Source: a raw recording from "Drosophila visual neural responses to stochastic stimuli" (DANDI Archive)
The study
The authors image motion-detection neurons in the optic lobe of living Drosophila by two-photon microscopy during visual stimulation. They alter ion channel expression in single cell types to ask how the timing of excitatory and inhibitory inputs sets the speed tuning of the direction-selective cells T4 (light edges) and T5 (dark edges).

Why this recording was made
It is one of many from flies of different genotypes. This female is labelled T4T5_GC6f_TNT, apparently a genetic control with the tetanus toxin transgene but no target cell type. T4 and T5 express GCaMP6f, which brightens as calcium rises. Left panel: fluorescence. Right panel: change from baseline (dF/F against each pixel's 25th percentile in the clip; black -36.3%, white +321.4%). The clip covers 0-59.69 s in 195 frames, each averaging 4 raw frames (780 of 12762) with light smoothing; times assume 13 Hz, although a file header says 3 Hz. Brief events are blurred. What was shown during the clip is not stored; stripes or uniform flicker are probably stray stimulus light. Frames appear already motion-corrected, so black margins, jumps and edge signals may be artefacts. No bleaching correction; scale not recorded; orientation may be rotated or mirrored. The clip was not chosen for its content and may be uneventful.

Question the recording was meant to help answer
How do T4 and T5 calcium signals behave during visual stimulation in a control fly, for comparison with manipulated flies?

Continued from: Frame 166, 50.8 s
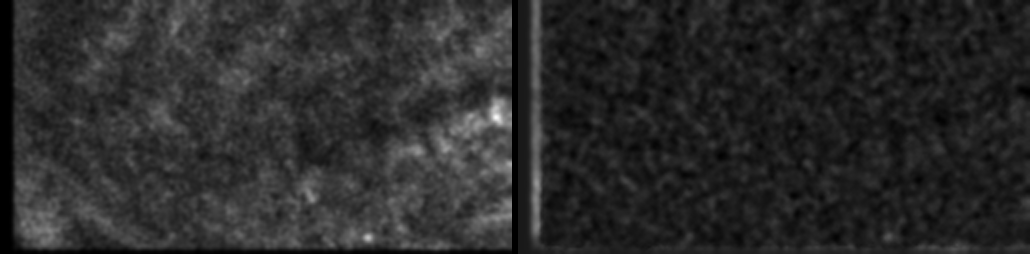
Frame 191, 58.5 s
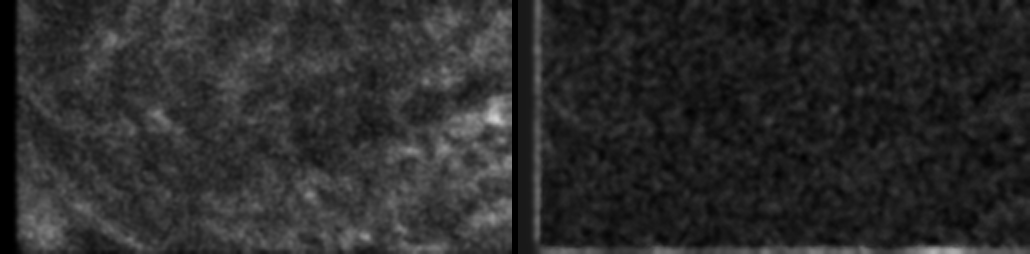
T4/T5 calcium stays near baseline, with no compact transient. Neither the row active at 33.2-34.8 s nor the neurites crossed at 45.5-47.7 s light up again. These cells probably receive little effective drive now. Diffuse fluorescence is back to its low level, about 6% below that before the last passage, as it was between 26 and 33 s; if stimulus light sets this level, the screen is dark and no edge is moving in view. Because dF/F is measured against each pixel's own low values, a steady calcium level would also go unseen.

The brain still makes small movements. At 53.2 s weak dF/F bands flank the dark gap beside the opposite arbors while the gap itself dips, and by 54.8 s most of this is gone. A rise paired with a dip fits arbors shifting against their resting image better than depolarization.

By 58.5 s a thin process parallel to the border is visible again with a faint dF/F trace, close to where one brightened at 11.7-12.0 and 35.4 s. The tissue is well aligned at this moment, so weak calcium entry is as plausible as refocusing, but the trace is too faint to decide.

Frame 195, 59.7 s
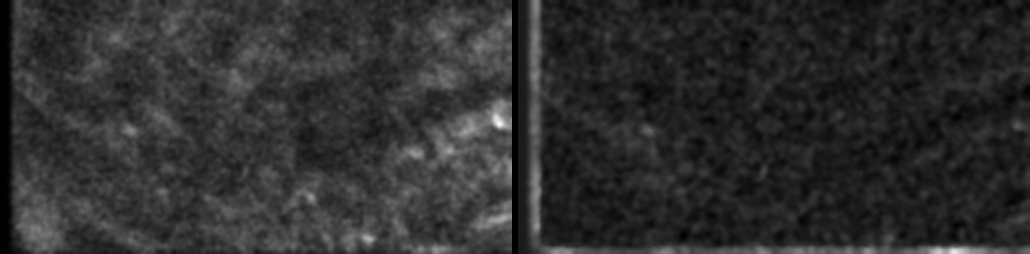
A new T4/T5 response may be starting at the corner as the clip ends. Between 58.5 and 59.7 s the thin process parallel to the border rises weakly (dF/F to about 0.2), and at 59.4 s two faint beads and a loose patch light up between it and the streak, partly remaining at 59.7 s. Diffuse fluorescence climbs by about 7% over the same second. These are the places where the front of 11.7 s began, and in other control flies stray stimulus light starts to rise again at about 57-59 s, so another edge may be entering view. The signals are still too weak to separate from tissue movement, and the band along the opposite arbors at 59.4 s, lost 0.3 s later as they sharpen, fits displacement.

Overall, this control fly shows four calcium fronts running through the same strip of T4/T5 arbors, each lasting about 2 s, against an otherwise quiet population. Two ran toward the opposite arbors, a strong one then a weak one 12 s later, and two ran back in the same strong-weak order. That pattern, matched in another control fly, points to moving edges as the drive. The stimulus itself is not recorded, so speed tuning stays unresolved.

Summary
T4 and T5 compare excitatory and inhibitory inputs that arrive with different delays, so motion in the preferred direction depolarizes them and lets calcium in. From other work, each reports motion in a small patch of visual space, and the optic lobe is arranged retinotopically (PMC5582866), so a moving edge should light up neighbouring arbors in turn. In this movie a small cluster was active from about 0.3-0.9 s until 3.1 s, during a diffuse rise at the start of the clip. Then four calcium fronts crossed the same strip of arbors, each in about 2 s. At 11.7-13.8 s a strong front ran from the curved border to the opposite arbors, and at 23.7-25.5 s a weak one followed the same way. At 33.2-35.4 s a strong front ran in reverse, and at 45.5-47.7 s a weak one followed it. Between fronts the population was quiet. The brain also moved repeatedly, notably at 15.7 s, but comparable movements outside the fronts produced no such signals.

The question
The movie answers this partly. In this control fly, T4/T5 calcium rose for roughly 0.6-1 s at each point as a front passed and then returned to baseline, if the assumed timing is right. The drive was probably visual: another control fly (Mi1 driver, no manipulation) shows fronts at nearly the same four times, with the same reversal after the second, and in control flies stray stimulus light rises around the first and third and falls around the second and fourth. Light edges (T4) followed by dark edges (T5), in one direction and then the other, would explain this. This fly's own diffuse fluorescence follows the same steps. The stimulus itself is not stored, so direction, speed tuning and the split between T4 and T5 remain inferred, and comparison with manipulated flies needs those records and many repeats.

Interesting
First, opposite directions favoured different arbors. The column beside the opposite arbors reached a dF/F of about 1.7 in the first front and 0.5 in the third; the edge of the opposite arbors reached about 0.3 and 2.0. The weak fronts favoured the same arbors as the strong one in their direction. These rows may be neighbouring lobula plate layers with opposite preferred directions. I am moderately confident; repeated edges in four directions with layer markers would test it.

Second, the curved border and corner patch responded in the two strong fronts and not in the weak ones, first or last according to direction. They may belong to cells driven by light edges, though what they are anatomically is unknown. Presenting light and dark edges separately would test this.

Third, at least two thin processes near the border brightened, one at 11.7-12.0 and 35.4 s and another at 46.8-49.5 s, mostly when a front was there. I think they are probably neurites carrying calcium, with some contribution from movement. A calcium-insensitive red marker would separate the two.

